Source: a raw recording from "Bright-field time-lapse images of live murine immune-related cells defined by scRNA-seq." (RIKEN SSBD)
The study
The depositors filmed single live mouse cells without labels, then isolated each with an automated cell picker and assigned its type by single-cell RNA sequencing. One set covers three cell lines (T cell, leukemia, hematopoietic progenitor), apparently imaged as a mixture (inferred from the file name); another covers primary blood mononuclear cells.

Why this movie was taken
It is one of many recordings in a collection pairing bright-field movies with sequencing-defined cell types, and was not chosen for a particular event. This cell was typed as the hematopoietic progenitor line. No treatment, stimulus or control is recorded; medium, temperature and substrate are unknown. Greyscale transmitted light, one focal plane, Nikon Ti2-E, 20x objective; brightness is optical contrast and depends on focus, not a reporter. 30 frames, 1 min apart, 0 to 29 min. The field is a 32 x 32 µm crop, enlarged 4x (0.08 µm per pixel as shown), with fixed contrast and no averaging. The crop appears re-centred on the cell in each frame (inferred), so travel across the dish cannot be read, and any neighbours or debris may shift because the crop moves.

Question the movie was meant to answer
What do the outline, size and internal texture of this cell look like over 29 min, and do they change?

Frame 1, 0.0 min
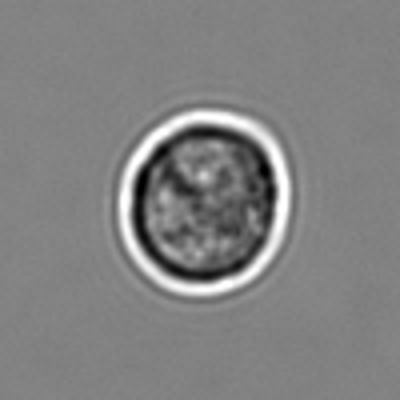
This is a single suspension-type blood progenitor, a cell from a line that in culture keeps dividing and usually stays rounded. Cortical tension, from an actomyosin shell beneath the plasma membrane, pulls such a cell toward a sphere, while osmotic balance set by ion pumps holds its volume. Progenitors of this kind generally carry a large nucleus in a thin layer of cytoplasm packed with ribosomes, mitochondria and vesicles, which motors and ATP-dependent agitation keep moving. With no stimulus recorded, the movie probes baseline behaviour: whether the cortex holds its shape, whether volume is steady, and how quickly the contents rearrange.

At the start the cell is intact and rounded, about 12 to 13 µm across and slightly longer in one axis, with one flank a little flattened. Its smooth, unbroken edge shows no bleb, protrusion or cleavage furrow, so the cortex appears to be under fairly even tension and the cell is neither crawling nor dividing in two. The strong refractive edge and mottled interior fit a dense, living cell rather than a swollen, lysed one. The granular texture probably combines organelles and nuclear material, but no nuclear boundary can be traced with confidence, so cell-cycle stage remains open. A dark oblique band beside a bright spot may be a fold, a nuclear indentation or clustered organelles; later frames can test whether it persists.

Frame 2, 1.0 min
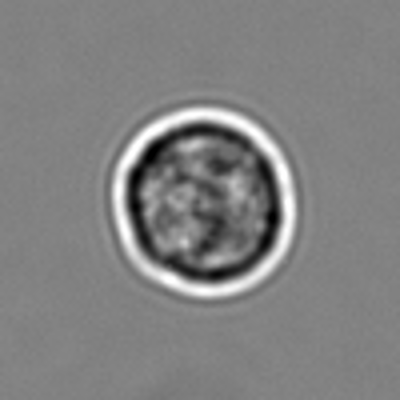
The progenitor stays rounded, but its contents look thoroughly rearranged within one minute. The oblique dark band and its neighbouring bright spot are no longer where they were. A branching dark zone now crosses the middle, and a bright spot lies nearer the opposite edge, though I cannot say it is the same one. The band was therefore not a fixed fold in this view. Either motors and ATP-driven agitation have shuffled organelles, or the loosely attached cell has rolled and shown another face. Rolling is plausible because so much of the texture changed together, but minute-spaced frames cannot separate the two.

The cell also looks rounder, its narrower axis having widened by slightly under 1 µm, with a shallow dent at the lower edge. Mild cortical relaxation or turning of a slightly ovoid cell would explain this better than swelling, which one focal plane cannot establish. The edge remains unbroken, without blebs or a cleavage furrow.

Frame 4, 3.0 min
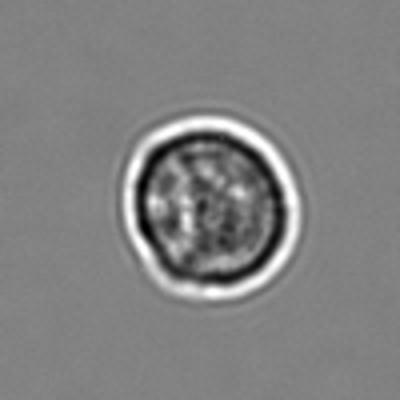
The progenitor's contents keep their layout over the last minute but turn together. By 2 min a bright streak had formed to one side of a darker central region, with a bright spot across from it. At 3 min streak, spot and small dark mark recur in the same relative arrangement, turned by about 20°, although the streak has broken into shorter pieces. Inner and outer parts turn alike, so the contents moved mainly as a unit, probably with the loosely attached cell, rather than organelle by organelle. Thermal agitation could suffice: by estimate, a free sphere this size in water turns roughly 15 to 20° per minute about each axis. Such turns about the other axes would bring a new face into focus, which could explain the wholesale change by 1 min. The darker region could be the nucleus, with vesicles or mitochondria crowded beside it, but its boundary is still unclear.

The cortex is also flexing gently: the outline turned slightly angular, then one lower flank flattened beside a low shoulder. Small, uneven changes in actomyosin tension could do this, as could a change in the cell's tilt. The cell looks slightly smaller, by up to half a micrometre, too little to claim volume loss from one plane. No bleb or cleavage furrow has formed.

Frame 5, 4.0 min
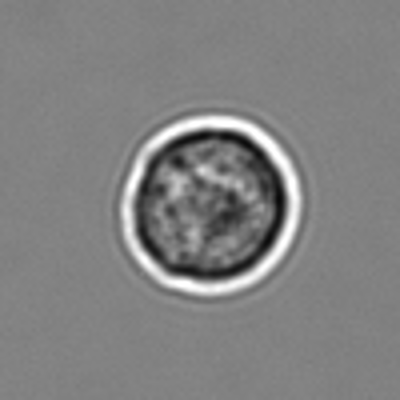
The progenitor's contents change unevenly this minute. The bright streak that had been breaking up is gone, leaving a softer patch and several small dark spots on that flank. Across the cell, a row of separate bright spots now reads as a nearly continuous arc in about the same position, and a dark patch persists beside the centre. Unlike the minute before, no single turn of the whole pattern accounts for this clearly. Local organelle movement, a small roll that brought part of another face into view, or a slight focus shift could each explain it. The dark spots may be vesicles or mitochondria, but they lie too close together to track across a minute.

The cortex is adjusting too: the flattened lower flank has filled out, the shallow dent at the lower edge remains, and a faint new one has appeared on the upper flank. Local tension changes or a small tilt could explain this. Overall size is essentially unchanged, with no bleb or furrow.

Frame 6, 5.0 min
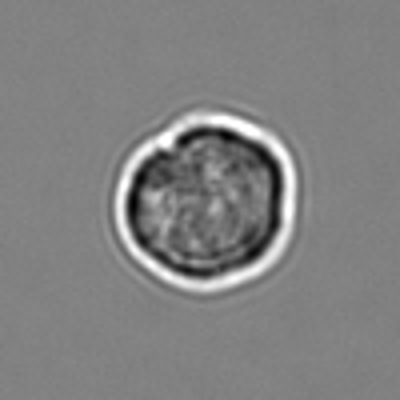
The progenitor's cortex has folded inward at one point, the largest departure from even tension so far. A sharp notch, roughly 1 µm deep, now cuts into the upper flank close to where the faint dent lay, while the lower dent has gone and the outline is more angular, with flattened stretches on the opposite side. A local actomyosin contraction could pinch the surface this way, as could a crease between two slightly bulging regions, or an existing fold turned into view. The notch is one-sided and the cell is no longer or narrower overall, so this is not evidence of division.

The contents have changed almost throughout: the bright arc and dark central patch are gone, replaced by softer texture with curved lines parallel to the lower edge. These might trace part of the nuclear envelope, but edge fringes or a focus shift could mimic them. No in-plane turn restores the earlier pattern, so a roll or tilt that exposed a different face, or a change of focus, is more likely than a simple spin.

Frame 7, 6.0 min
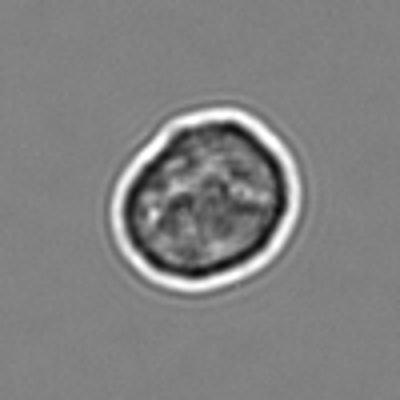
The progenitor's cortex is releasing the inward fold: the sharp notch on the upper flank has opened into a broad, shallow dent at nearly the same place. This fits a brief local contraction relaxing, since cortical actin typically turns over within a few tens of seconds in other cells [PMC6080608]. A crease being pulled smooth, or a fold tilting out of focus, could look the same. The release also argues against the indentation having been the start of a cleavage furrow. The neighbouring surface stays angular, with straighter flanks and an oblique axis about 0.5 µm longer, so tension is still uneven, while overall size is little changed.

The contents are again largely redrawn, with small bright spots and dark curved patches replacing the softer texture. The dent's steady position argues against a large turn of the surface, but the contents could have moved beneath it; organelle movement, a modest tilt or a focus change also remain. The curved lines beside the lower edge have gone, which weakens their reading as nuclear envelope.

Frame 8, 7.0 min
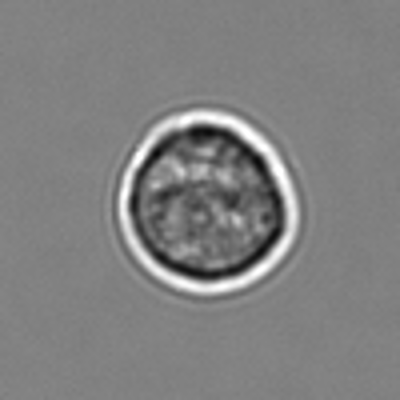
The progenitor's cortex has largely finished smoothing out its fold: two minutes after the notch was sharpest, the dent has filled in and that flank is convex, with only a softer stretch of edge nearby. Recovery over a couple of minutes fits a transient local contraction relaxing while cortical tension and internal pressure restore the curve, although a small roll could have carried the last of the dent out of view. Tension is not yet even, because the opposite upper flank is now straighter and meets the rounded lower side at a blunt corner. The oblique long axis has shortened by nearly 1 µm, leaving the cell about 12.5 µm each way, which is rounding rather than clear volume loss.

Inside, bright patches form a broken band across the upper part, above dark patches and a more even, fine-grained lower region. A roughly similar layout was present a minute ago, and it fits somewhat better if the pattern has turned by about 40°, though that match is not decisive. The contents may therefore have turned with the cell, or organelles may have shifted around a slower body, possibly the nucleus; no envelope is traceable.

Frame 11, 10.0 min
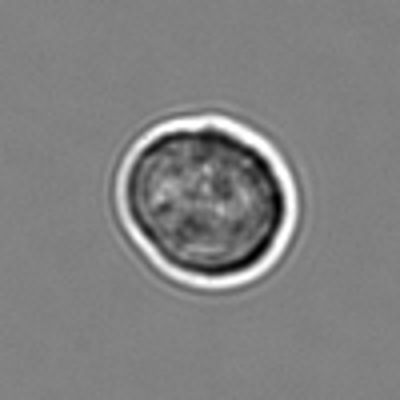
The progenitor's cortex is still cycling between relaxation and local deformation. By 8 min the blunt corner has rounded out, by 9 min the upper edge forms a low peak, and at 10 min this has become a small point between straightened stretches of edge while the opposite lower flank flattens. Uneven actomyosin tension that pulls in the flanks and leaves a corner between them, or tilting of an irregular surface, could produce this. From 8 to 10 min the cell becomes about 1 µm shorter in one axis and about 0.5 µm longer across. Its projected area is the smallest so far, some 6% below the minute before, which one plane cannot turn into volume loss; no bleb or cleavage furrow appears.

Inside, a dark central patch at 8 min becomes a dark ring around a paler core at 9 min, then fades. Much of the surrounding pattern holds from 8 to 9 min, so the ring probably developed from the patch. It may be organelles around the centrosome or a nuclear feature, but a centred ring in a near-round cell can also come from defocus. At 10 min softer texture and fine lines parallel to the edge return, as at 5 min, so focus or tilt may explain part of both episodes, and the lines are more likely edge fringes than nuclear envelope.

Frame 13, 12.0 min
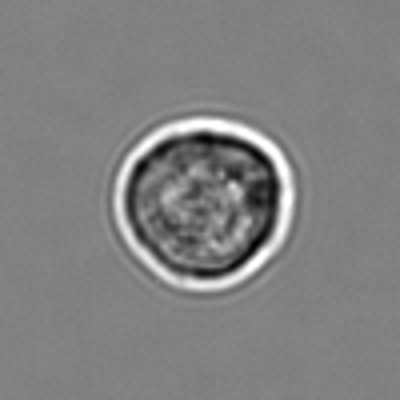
The progenitor's cortex takes on another angular shape and then mostly rounds up, all within two minutes. By 11 min the upper point has given way to a flat edge, and one side forms a low, blunt peak between straight to slightly hollow flanks. At 12 min that side is gently curved again, though both lower flanks remain somewhat flattened. Uneven actomyosin contraction could pull in the flanks and leave a corner between them; a brief actin-driven bulge or a rolling, irregular surface could look similar. The peak was broad-based and short-lived, unlike a rounded bleb or a sustained crawling front. Cell size changes little, and no cleavage furrow forms.

Inside, scattered bright spots at 11 min give way to softer texture, with a new dark patch beneath the side that had peaked and a bright spot next to it. The match in position suggests a surface fold tilted into view or organelles rearranged by the deformation, but one plane cannot decide between them.

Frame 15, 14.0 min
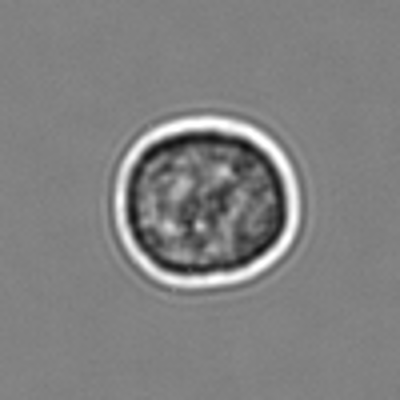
The progenitor's cortex repeats its cycle of local pulling-in and relaxation, this time at the lower side. By 13 min the flanks that were already flattened have straightened further, one turning slightly hollow, and the surface between them forms a blunt point, making the cell nearly 1 µm longer in that direction. By 14 min the point has been smoothed away and the cell is a broad oval, now longer across the former axis by a similar amount. Uneven actomyosin tension that shifts around the shell could do this at nearly constant volume; turning of an irregular cell could too. The lengthening reverses within a minute and no furrow forms, so it is not division.

A dark ring around a paler core returns near the cell centre at 13 min, then gives way to bright spots and an oblique dark zone. Its return while the outline was angular slightly weakens the defocus explanation, but the structure remains unidentified. The dark patch under the earlier peak was gone by 13 min, so it was also transient.

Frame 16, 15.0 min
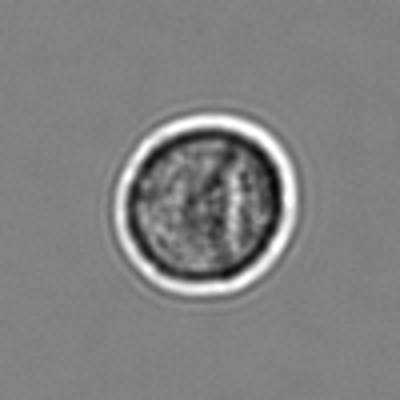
The progenitor's cortex has evened out its tension, turning the broad oval of a minute ago into the roundest outline for several minutes. The short axis has grown by roughly 0.7 µm while the long axis has shrunk by less, which fits a relaxing actomyosin shell or an oval cell tilting, rather than proven swelling; a spin within the focal plane would leave an oval just as long. Only slight kinks remain on the lower and upper flanks, and no bleb or furrow has formed.

Inside, a nearly straight bright streak about 7 µm long now lies off-centre beside a dark band, while the scattered bright spots have gone. A fainter streak and an oblique dark zone lay nearby at 14 min, tilted by about 20° relative to the present ones. The rest of the pattern also fits best with a turn of about that size, so this is probably the same feature, turned with the contents and better focused. It could be a nuclear edge or cleft, a surface fold, or lined-up organelles. A metaphase plate seen edge-on is possible, but its off-centre position gives little support; a plate should persist for minutes.

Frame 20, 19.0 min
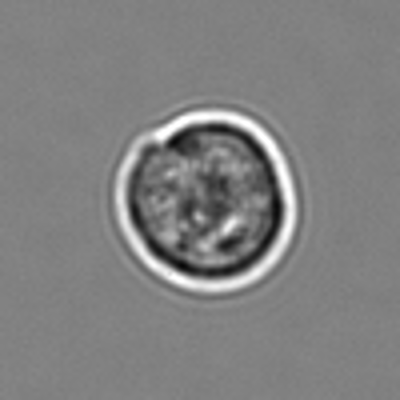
The progenitor's cortex goes from nearly round to sharply folded in four minutes. The lower flanks are slightly pulled in at 16 min, a low peak and opposing point form by 17 min, and these soften into a broad oval at 18 min. By 19 min a narrow notch has cut into the upper flank, much like the one at 5 min. Local actomyosin contraction could draw it in, but the fainter edge on one side could also mean a small lobe bulging beside a crease. A dark patch lies directly beneath the notch and is probably its shadowed inner face; whether the patch at 12 min, which had no dent over it, was also a fold stays open.

The long bright streak holds its place through 16 min, shortens and breaks by 17 min and is nearly gone at 18 min, without any chromosome separation. This further weakens the metaphase-plate reading. The contents barely turn over 15 to 16 and 17 to 18 min. By 19 min a short bright bar and a dark spot, lying side by side like the remnant of the streak and its neighbouring dark spot, have swung about 40° around the cell centre, and the rest of the pattern fits best with a turn of that size. The contents, or the whole cell, have therefore probably turned.

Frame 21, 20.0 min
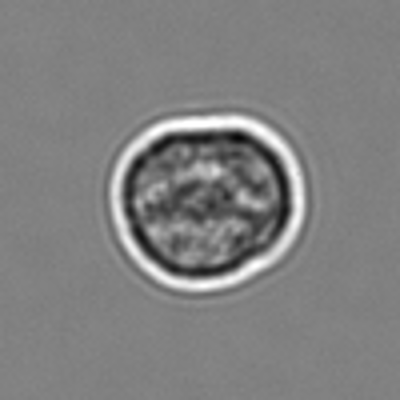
The progenitor's cortex releases its sharp upper fold within a minute and becomes a flattened oval, while a shallower dent appears on the opposite lower flank. The cell is about 1 µm longer across and roughly 0.6 µm shorter in the other direction. The upper edge is now nearly straight with blunt corners, and only a slight kink remains near the old notch. Actomyosin tension easing at one site and rising at another could do this, but so could a roll that carries one crease out of view and brings in another. The one-sided, shallow dent does not suggest cleavage, and the slightly larger outline cannot establish swelling from one plane.

Inside, the bright bar and dark spot have vanished, with a broken bright band and a mottled dark central zone in their place. The new dent lies close to where the pair was, so the pair may have been a surface fold that turned toward the rim. However, a similar bright and dark pair was present for the preceding few minutes and appeared to turn with the contents, so an internal structure that has now left focus fits equally well. Such wide redrawing makes some out-of-plane rolling likely.

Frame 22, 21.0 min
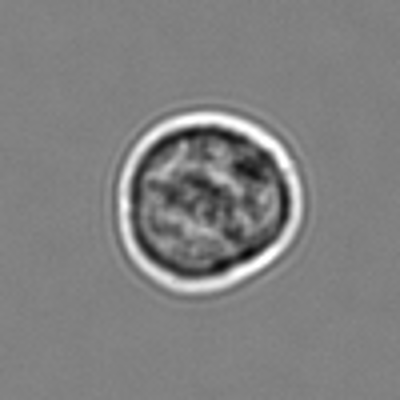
The progenitor's contents turn by about 30° as a unit while its cortex eases out of the flattened oval. The mottled dark central zone and the bright streaks around it keep their arrangement, and inner and outer parts swing by the same angle, so this is turning rather than organelles rearranging one by one. The dent on the lower flank does not follow: it opens into a broad, almost straight stretch in the same place. Either the contents turned inside the cortex, or the whole cell turned while the deformation shifted along the shell; without a surface marker these cannot be separated.

The straight upper edge has domed upward, making the cell about 0.7 µm narrower across and slightly taller, so it is rounder again. A local actomyosin contraction relaxing or spreading along the shell fits, with internal pressure pushing the upper surface out. Tension is still uneven, because the upper flank on the dented side has flattened and ends in a slight kink. A compact dark patch has appeared just inside it, with no counterpart in the turned pattern. It could be a shallow fold, a tilted piece of surface or clustered organelles. No bleb or cleavage furrow has formed.

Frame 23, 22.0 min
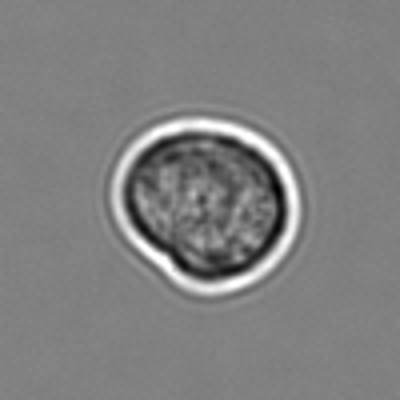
The progenitor's cortex has swapped one deformation for another: the flattened lower flank has filled out and its flattened upper neighbour has rounded, while a shallow, sharp-edged dent now indents the other lower flank. Actomyosin tension could have eased at the first site and risen at the second. In-plane turning by roughly a sixth of a revolution could instead have carried the same indentation around, although the fold had been opening, so it would also have had to sharpen, and the interior does not match its earlier pattern at any such turn. The cell changes by less than 0.5 µm in either axis, and the dent has no partner opposite, so this is neither clear volume change nor cleavage.

The contents are redrawn almost completely. The dark patch inside the upper flank has gone as that flank rounded, consistent with a fold relaxing or turning away, and the coarse mottling has given way to finer, softer texture. Similar softening accompanied the notch at 5 min and the pointed outline at 10 min, so tilt or focus probably contributes again. A faint line runs inward from the dent, possibly a crease continuing over the surface, though an internal boundary is also possible.

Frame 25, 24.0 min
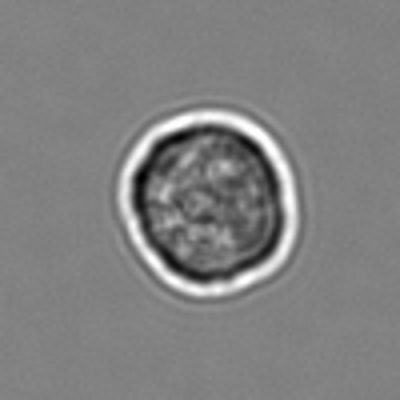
The progenitor's cortex again releases one fold and forms another, with the cell's long axis switching direction. By 23 min the sharp dent on the lower flank has opened into a long, nearly straight stretch at about the same site, as a local contraction would on relaxing. By 24 min the stretch has mostly filled out, while a small dent indents the lower edge nearby, leaving a blunt shoulder beside it, and the opposite upper flank has flattened. Over the two minutes the cell becomes about 1 µm narrower across and nearly 1 µm longer in the other axis, so shifting actomyosin tension at nearly constant volume fits, as does some turning. The contents cannot decide, because they match poorly from minute to minute with or without a turn. No cleavage furrow or bleb appears.

A blurred dark patch lies inside the straightened flank at 23 min and disappears as it fills out; another small one lies inside the newly flattened flank at 24 min. These two could be shallow folds, but dark patches elsewhere have lain under rounded edge too, so the pairing is only suggestive. The line running in from the earlier dent is no longer traceable, so a lasting internal boundary is less likely.

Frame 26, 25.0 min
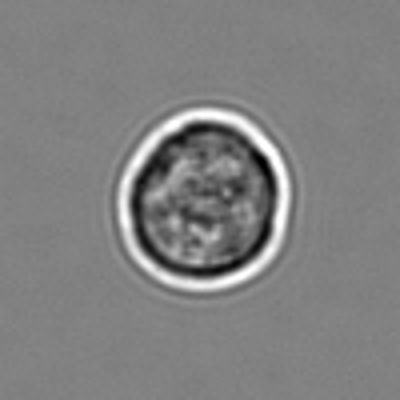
The progenitor's cortex relaxes on its lower side while pulling in further on the upper side. The small lower dent and its blunt shoulder have smoothed into an even curve. The already flattened upper flank is now straighter and slightly hollow, and the flank across from it has straightened too, leaving a low dome between them. Actomyosin tension easing below and rising on both upper flanks could do this. Each axis shrinks by less than 0.5 µm, so no volume change is established, and no bleb or furrow appears.

The dark patch inside the first upper flank has enlarged, darkened and merged with the rim as that flank pulled in, which fits a surface fold here, though clustered organelles are not excluded. A dark bar near the centre and a bright patch in the upper part also keep roughly their places, and the pattern as a whole matches the previous minute without any turn, so a large roll is unlikely this minute. Around them, finer texture is redrawn and a compact bright spot has appeared off-centre, probably through local organelle movement or slight tilt.

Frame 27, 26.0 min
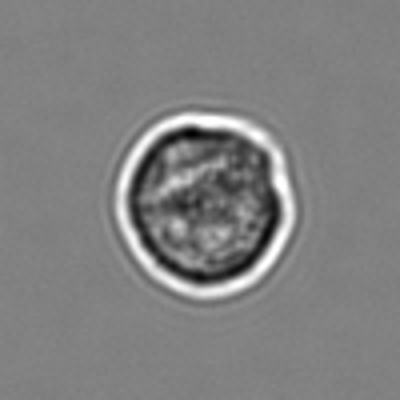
The progenitor's cortex releases its upper fold on one side and folds more sharply on the other. The hollow flank has filled out into an even curve and its dark patch has vanished with it, which fits a surface fold relaxing. The opposite upper flank, already straightened, now carries a dent with a blunt shoulder above it. Actomyosin tension rising there could pull the surface in, but the thin, faint edge along the shoulder also allows a small lobe bulging beside a crease. The cell is only about 0.5 µm wider, and the one-sided dent does not suggest cleavage.

Inside, a bright oblique streak between 6 and 7 µm long now borders a dark central zone, resembling the one at 15 min. It runs through two earlier bright patches, so organelles or a nuclear edge may have come into line, though a slight tilt could do this. Two bright patches in the lower half stay nearly in place, arguing against a large roll, while the central dark bar and compact bright spot are gone.

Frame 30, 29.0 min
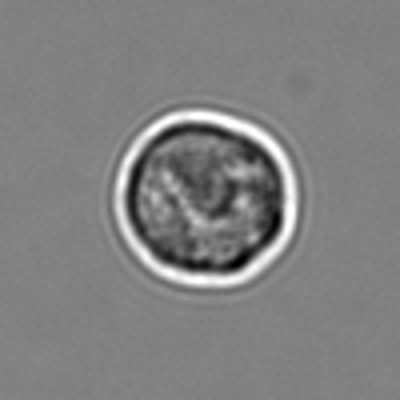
The progenitor's contents turn as a unit again, by about 25° between 26 and 27 min, in the same sense as the turn at 20 to 21 min. The bright streak, the dark zone it borders and the bright patches below swing together, so this is not local reorganisation. The dent on the upper flank stays at the same place and opens into a straight flank, so the contents turned relative to this cortical deformation. The pattern then holds its orientation to 28 min while the streak blurs, probably through slight tilt or focus change. At 29 min most of it is redrawn, and a bent bright line borders a darker, rounded region, possibly the nucleus or its indentation, but one frame cannot settle this.

The cortex releases one fold and draws in elsewhere. By 28 min the lower flank opposite is slightly hollow and the cell about 0.5 µm longer. By 29 min that flank is round, the other lower flank has flattened over a dark patch, possibly a shallow fold, and the cell is about 1 µm shorter and 0.7 µm wider. Shifting actomyosin tension at near-constant volume fits, though rolling may contribute.

Over 29 min, the cell repeatedly reshapes without clear volume change, sustained crawling, obvious blebbing or division.

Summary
A suspension-type blood progenitor stays round because its actomyosin cortex pulls inward against internal pressure, while ion pumps help set its volume; this is known from other cells. Here the cell remained intact and about 12 to 13 µm across while its surface repeatedly folded and relaxed. It began smooth and slightly oval. A sharp notch cut the upper flank at 5 min, opened by 6 min and had largely filled by 7 min. Pointed or angular outlines followed at 10, 11 and 13 min, an oval at 14 min and near-roundness at 15 to 16 min. Another upper notch at 19 min released within a minute, then dents appeared on different flanks until the end, including a sharp one at 22 min. Shifting cortical tension probably drives much of this. The contents clearly turned as a unit in some minutes (about 20° at 2 to 3 min, 30° at 20 to 21 min, 25° at 26 to 27 min; less certainly 20° at 14 to 15 and 40° at 18 to 19 min), held still in others, and were redrawn beyond recognition in many. Turning in and out of the focal plane therefore probably explains much of the changing texture. No obvious bleb, division or sustained protrusive front formed, though blebs briefer than a minute could be missed.

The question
The movie answers this partly. The outline clearly changes: rounded at 0 min, broadly dented at 6 min, oval at 14 min, sharply dented at 22 min and flattened on one lower flank at 29 min. Individual axes change by up to about 1 µm per minute, tending to go in opposite directions. Projected area fluctuates by about 3% around its mean with no sustained trend; one plane cannot give volume. The texture is granular throughout and its pattern changes between most frames, from scattered spots (14 min) to finer mottling (22 min) to a bent bright line (29 min). Turning accounts for the clearest matches between frames; where no match remains, organelle movement, out-of-plane rolling and focus cannot be separated. No nucleus can be outlined confidently. Other recordings of the same line range from a similar angular, rounded cell to one that pushes out large lobes, so one cell cannot define its type.

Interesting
1. Folds often open in place over one to two minutes (5 to 7, 20 to 22, 22 to 24 min), while new ones appear elsewhere. This could be local actomyosin contraction and relaxation; cortical actin typically turns over within tens of seconds [PMC6080608]. I am confident the deformation is real, less so of the cause. Myosin and F-actin reporters in faster 3D imaging, with and without blebbistatin, would test it.

2. At 20 to 21 and 26 to 27 min the contents turn 25 to 30° while the dent on the surface stays where it was. The turn is well supported; whether the contents slid inside the cortex, or the whole cell turned while the deformation shifted along it, is open. By estimate, thermal agitation alone could turn a free sphere this size by 15 to 20° per minute, so no motor is required. Surface-bound beads together with a DNA dye would show which part turns. Dark patches just inside the rim sometimes accompany folds (19, 23 to 26 min) but show no consistent link to flattened flanks over the movie, so reading them as folds is low confidence.

3. A bright streak about 7 µm long beside a dark zone appears at 15 to 16 and 26 to 27 min, and a bent line borders a rounded dark region at 29 min. The streak at 26 to 27 min turns with the rest of the contents. These could be nuclear edges or indentations, but confidence is low and they may be unrelated. A live DNA dye and a nuclear-envelope marker would test this.

